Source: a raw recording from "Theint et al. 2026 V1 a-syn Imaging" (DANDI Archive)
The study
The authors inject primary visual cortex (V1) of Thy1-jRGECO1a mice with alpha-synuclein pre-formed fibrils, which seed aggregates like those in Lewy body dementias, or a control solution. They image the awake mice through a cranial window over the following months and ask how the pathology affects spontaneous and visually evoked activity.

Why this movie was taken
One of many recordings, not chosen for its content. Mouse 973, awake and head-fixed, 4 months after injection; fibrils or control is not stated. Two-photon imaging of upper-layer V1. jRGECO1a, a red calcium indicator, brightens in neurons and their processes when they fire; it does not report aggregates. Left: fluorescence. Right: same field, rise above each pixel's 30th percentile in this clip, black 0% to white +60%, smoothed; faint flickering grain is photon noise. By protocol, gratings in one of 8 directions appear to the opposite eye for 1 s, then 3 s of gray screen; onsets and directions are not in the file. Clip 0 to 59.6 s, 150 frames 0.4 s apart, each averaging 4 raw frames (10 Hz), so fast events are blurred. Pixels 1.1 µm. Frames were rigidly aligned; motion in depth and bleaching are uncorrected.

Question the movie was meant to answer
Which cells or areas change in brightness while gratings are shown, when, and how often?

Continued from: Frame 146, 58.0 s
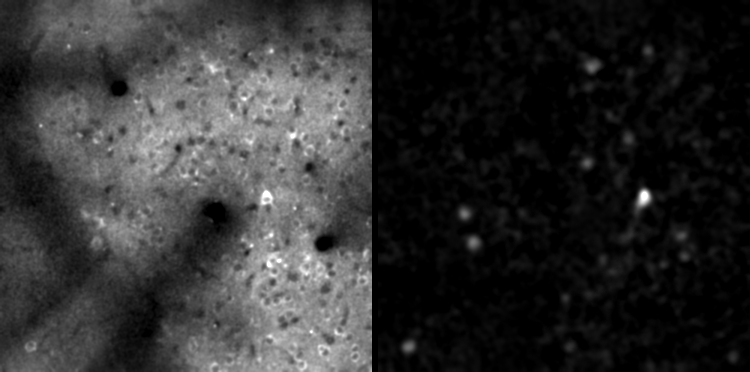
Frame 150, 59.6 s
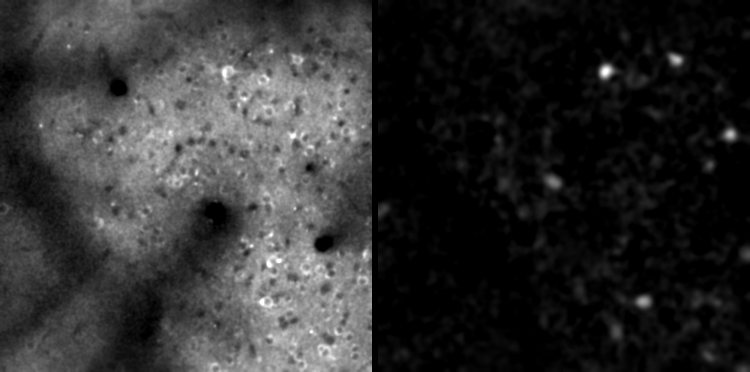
V1 ends the clip with a rapid turnover of single neurons over a weak neuropil rise. The neuron right of the central vessel falls from near the +60% limit to about 25% by 58.4 s and 12% at 58.8 s, which calcium clearance can explain once its burst ends, while the lower-left cell's ring vanishes too.

The neuron left of that vessel follows: 43% at 58.4 s, about 59% at 58.8 s, 29% at 59.2 s and 9% now. Its ring stays visible through 59.2 s, which favours a spike burst. The same cell brightened at 6.8, 26.8, 38.8 and 50.8 s, always at this point of the 4 s cycle but only on some trials, as a direction-selective neuron might. The shared change in depth may help to reveal it. The neuron near the top that burst at 11.2, 19.2 and 35.6 s climbs over four frames to about 55% as its ring brightens, as accumulating calcium predicts.

The faint rise at 58.4 s comes 4.0 s after that at 54.4 s, compatible with the trial rhythm. Lower-left neuropil then drops to its floor, perhaps through movement. New cells at upper and lower right appear too late to test by decay.

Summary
Excitatory V1 neurons admit calcium when they spike, and jRGECO1a reports this in their somata and in the surrounding neuropil of dendrites and axons. Throughout the clip, activity stayed sparse and rotating: scattered single neurons brightened, usually for about a second, and others replaced them. In related Thy1-jRGECO1a mice the signal halves in about 0.11 to 0.18 s [PMC6181368], so signals lasting longer imply continued firing, and falls within one frame need no defocus. The strongest probable bursts came near the top (11.2, 19.2, 35.6 s), left of the central vessel (6.8, 26.8, 58.8 s), above it (22.8, 32.4, 49.6 s) and to its right (57.6 s).

A 4 s cycle ran beneath this pattern. Fine structure, including dark unlabelled features, shifted slightly in each of the 15 cycles, near 2.4 to 2.8 s and every 4 s after, so the cortex probably moved a little on every trial. Strong neuropil rises with bright branched processes came on only six of these (2.4, 14.4, 22.4, 34.4, 46.4, 54.4 s), so movement alone may not explain them. The rises at 5.6 and 11.6 s fell outside that phase and are more plausibly neural. Uniform dimming at 48.0 and 56.0 s suggests movement more than silencing. Mean brightness declined by about 6% over the minute, so late activity may read low.

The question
Partly. The movie shows which cells brightened and when, and much of that change is locked to the 4 s trial period, but onsets and directions are missing. About a third of the variance in mean brightness follows a 4 s cycle. So does another gratings recording of this mouse, with a similar structural shift, while its black-screen recording a month later shows no such cycle. The stimulus therefore probably drives part of the signal, through vision, movement or both.

Among single cells, the one left of the central vessel brightened only at one point of the cycle, strongly on some trials and hardly at all on others with a similar shift. The top cell's four largest signals were about 8, 16 and 24 s apart. Both could be direction-selective responses. Other well-supported bursts, such as that at 39.6 s, fell at other phases and may be spontaneous. Response rates, direction preference and any effect of pathology cannot be judged.

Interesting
1. The cortex seems to shift on every trial, while the neuropil rise varies from negligible to about 15%. Gratings may trigger a small movement, with vision or arousal setting the rise. I am fairly confident of the cycle, moderately of the movement, and unsure how much of the six large rises is calcium, since their shifts may be slightly larger. Stimulus logs, body video and a calcium-independent structural marker would test this.

2. Some neurons recur at trial multiples. The cell left of the central vessel and the one near the top are the best candidates for grating drive; cells at the right and lower right accompany the top one at both 11.6 and 59.6 s. They could share tuning, but return to one depth could help reveal them. Confidence is moderate for the first two and low for the group. Volumetric imaging over many repeats of each direction would decide.

3. Somata and neuropil can dissociate: the top cell is bright over raised neuropil at 11.6 s but over near-floor neuropil at 35.6 and 59.6 s, as is another cell at 39.6 s. Local firing may sometimes occur without broad input. Confidence is low to moderate, since movement or blood absorption could dim neuropil. Motion-corrected imaging with separate axonal and somatic indicators, plus a hemodynamic control, would test it.

